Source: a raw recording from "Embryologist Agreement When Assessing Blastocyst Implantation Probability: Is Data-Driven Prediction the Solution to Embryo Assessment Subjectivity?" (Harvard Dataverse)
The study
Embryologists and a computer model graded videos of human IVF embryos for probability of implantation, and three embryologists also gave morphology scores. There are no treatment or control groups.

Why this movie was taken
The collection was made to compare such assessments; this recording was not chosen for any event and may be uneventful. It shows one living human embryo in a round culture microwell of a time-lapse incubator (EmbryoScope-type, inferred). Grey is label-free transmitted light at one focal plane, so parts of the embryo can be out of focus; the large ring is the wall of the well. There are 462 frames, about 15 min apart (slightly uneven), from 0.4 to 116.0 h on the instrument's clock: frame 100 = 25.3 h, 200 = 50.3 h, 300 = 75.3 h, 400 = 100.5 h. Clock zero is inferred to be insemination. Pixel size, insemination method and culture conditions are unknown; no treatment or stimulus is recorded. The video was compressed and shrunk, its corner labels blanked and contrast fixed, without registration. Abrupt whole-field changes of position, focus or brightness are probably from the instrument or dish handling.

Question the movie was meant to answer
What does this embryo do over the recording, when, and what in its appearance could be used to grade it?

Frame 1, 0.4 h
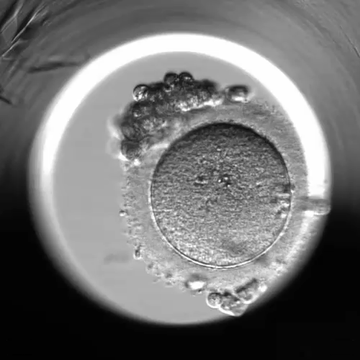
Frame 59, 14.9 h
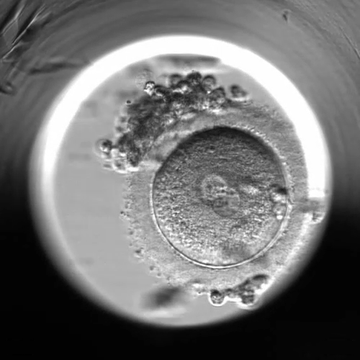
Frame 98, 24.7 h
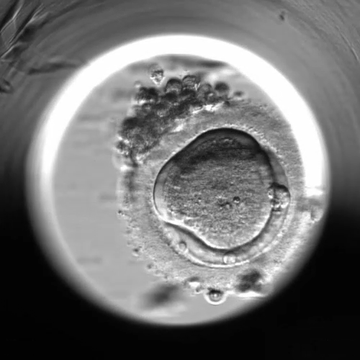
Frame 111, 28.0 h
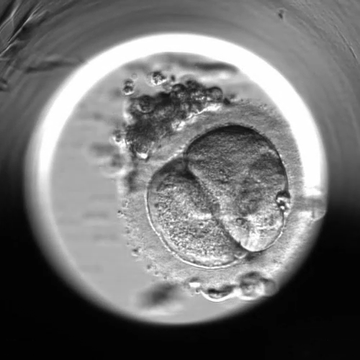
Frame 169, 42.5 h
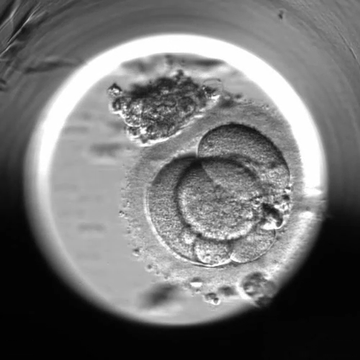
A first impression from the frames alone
The first cleavage may have produced two overlapping cells at about 23.5 h and then reversed, instead of being a slow single furrow. Seen: at 23.5 h two arcs cross the embryo and enclose a lens-shaped central zone. Granular material lies on both sides of the lens, including the side holding the small polar-body-like bodies. By 24.7 h there is one lobed mass in a widened perivitelline space, and stable furrows come only later. Known: two blastomeres overlapping along the optical axis give a lens of this kind, and reverse cleavage occurs in human embryos. Inference: the earlier note read this as the cell drawing away from the zona, but a brief two-cell state followed by re-fusion or an abscission failure fits at least as well. A cell elongated along the light path inside empty perivitelline space is the main alternative.

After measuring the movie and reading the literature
First division real; its reversal not shown
A fertilised human egg showed two overlapping cells, or nearly divided halves, at about 23 hours; over the next hour they seemed to merge, but the pictures fit cells shrinking and rolling over each other at least as well as a reversed division, and one focal plane cannot settle it.

The decisive tests, other focal planes, membrane continuity and nuclear count, could not be run. What follows narrows the claim without settling it.

The first reader saw two arcs crossing a zygote at about 23.5 h and proposed that two cells formed and then reversed. The first half holds as two cells or nearly divided lobes. The second is not shown.

Pronuclei vanish at frames 81-82. The zygote is an unbroken disc until 90, loosens in 91, and in 92 (about 23.3 h) carries two crossing outlines. The left has 0.81 of the zygote's diameter, near the 0.79 of a half-volume sphere; the right has 0.91, too large for an equal spherical half, so it must be flattened or unequal. The background does not jump. The lens appears at first division in 4 of 4 embryos, this one and three others. It is a projection of a three-dimensional division, and that is how it should be read.

Over the next hour the contour contracts to about 0.72 of the zygote's area. The claimed reversal needs the internal boundary to vanish. In the cleanest direction an inner edge is present in 11 of 11 frames 94-104, and in 10 of 11 it exceeds the undivided maximum; the exception is frame 98, the very frame at issue. In other directions some dips are weak or may be the outer outline. An inner edge may also be a groove in one lobed cell. In NLCV_987 arcs fade by eye in frames 97-98 and return by 100 while the two-lobed outline stays, so fading alone is poor evidence of fusion. But a numerical edge index did not register that fading, and I do not use it.

My inference, untested, is that the cells shrank and rolled, with ruffling in 101-107, and settled by about 28 h. A next division at about 33 h fits a first division at 23.3 h. At 107-108 a third compartment seems to appear and fade by 110; this may be a real merging, later than the claim.

Single-plane projection could have produced the apparent merging, and it could equally hide a bridge or fusion. The lens spans consecutive, unaveraged frames.

The record mentions none of this; the paper was not found. Nearest known is movement after first division in 966 embryos. Reverse cleavage and failed cytokinesis are also known. What is left is a modest caution from one embryo.

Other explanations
(1) Reversal between 92 and 98, complete or partial: failed abscission, fusion, or an incomplete first furrow in a cytokinesis prolonged to 27.8 h. For: contour contracts; inner edge weakest in frame 98; three compartments later. Against: an inner edge remains visible; similar fading by eye in NLCV_987. A cytoplasmic bridge cannot be excluded. 0.20.
(2) One undivided cell withdrawing from the zona or elongated along the light path at 23.5 h. For: perivitelline space opens in 95-99. Against: two crossing outlines, as at first division in all three other movies. 0.04.
(3) Focus jump, compression or stage artefact creating the lens. Against: background and registration steady across 91-93. Under 0.01.
(4) Separate later event, not the one claimed: at 107-108 three compartments seem present and one border fades by 109-110. Either real merging (about 0.25) or the hidden cell's edge sweeping past. Undecided.

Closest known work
Nearest: PMC6521525 (opened): blastomere movement after first division in 966 human embryos; bouncing 56.2%, wobbling 20.1%, twist-and-crumble 23.7%; mean duration 3.84 h. Same: shrinkage, rolling, shape change or fragments after division. Differs: the passages read do not discuss overlap imitating reverse cleavage. Left as new: at most that caution, from one embryo.
PMC9356443 (opened): reverse cleavage, meaning blastomere fusion or failed cytokinesis, 25.9% of blastocysts as printed in the abstract. Same as the claimed event; not demonstrated here.
PMC5484709 (opened): failed cytokinesis (furrow appears, cell becomes one again), 1.6% of normally fertilised embryos, 26.3% of haploid parthenotes. Same as rival 1.
PMC11063553 (opened): reverse cleavage annotated to day 3; blastulation 41.7%; live birth 33.0% versus 30.8% without abnormal cleavage. Same category.
PMC5081708 (opened): mentions fusion of blastomeres right after division among excluded embryos.
PMC13218983 (opened): lists reverse cleavage under 'other' abnormal cleavage. Background.

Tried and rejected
24-direction edge index: dropped as evidence against reversal. It rises at division in all four movies, but stays 21.2 and 26.2 in NLCV_987 frames 97-98 when the arcs look faint, so it does not detect their loss, and it falls to 14.2 in SDYT_1492 frame 112 when two cells are plain. It mixes inner and outer edges.
Texture: SD 17.9-20.6 in the lower right zone in 92-94 against 19.7-23.3 in 84-91-type undivided frames (measured 86-91), but 18.7-27.1 after clear space opens (97-100), so it cannot tell cytoplasm from space; that the zone is cytoplasm in 92-94 rests on the eye.
Projected area 0.72 in frame 98: fits stacked cells or one reshaped cell; not used.
Nuclei by eye in 111-170: none secure.
All ellipse points and the frame 98 outline were hand-placed. The fixed-angle test was not run on the other movies.

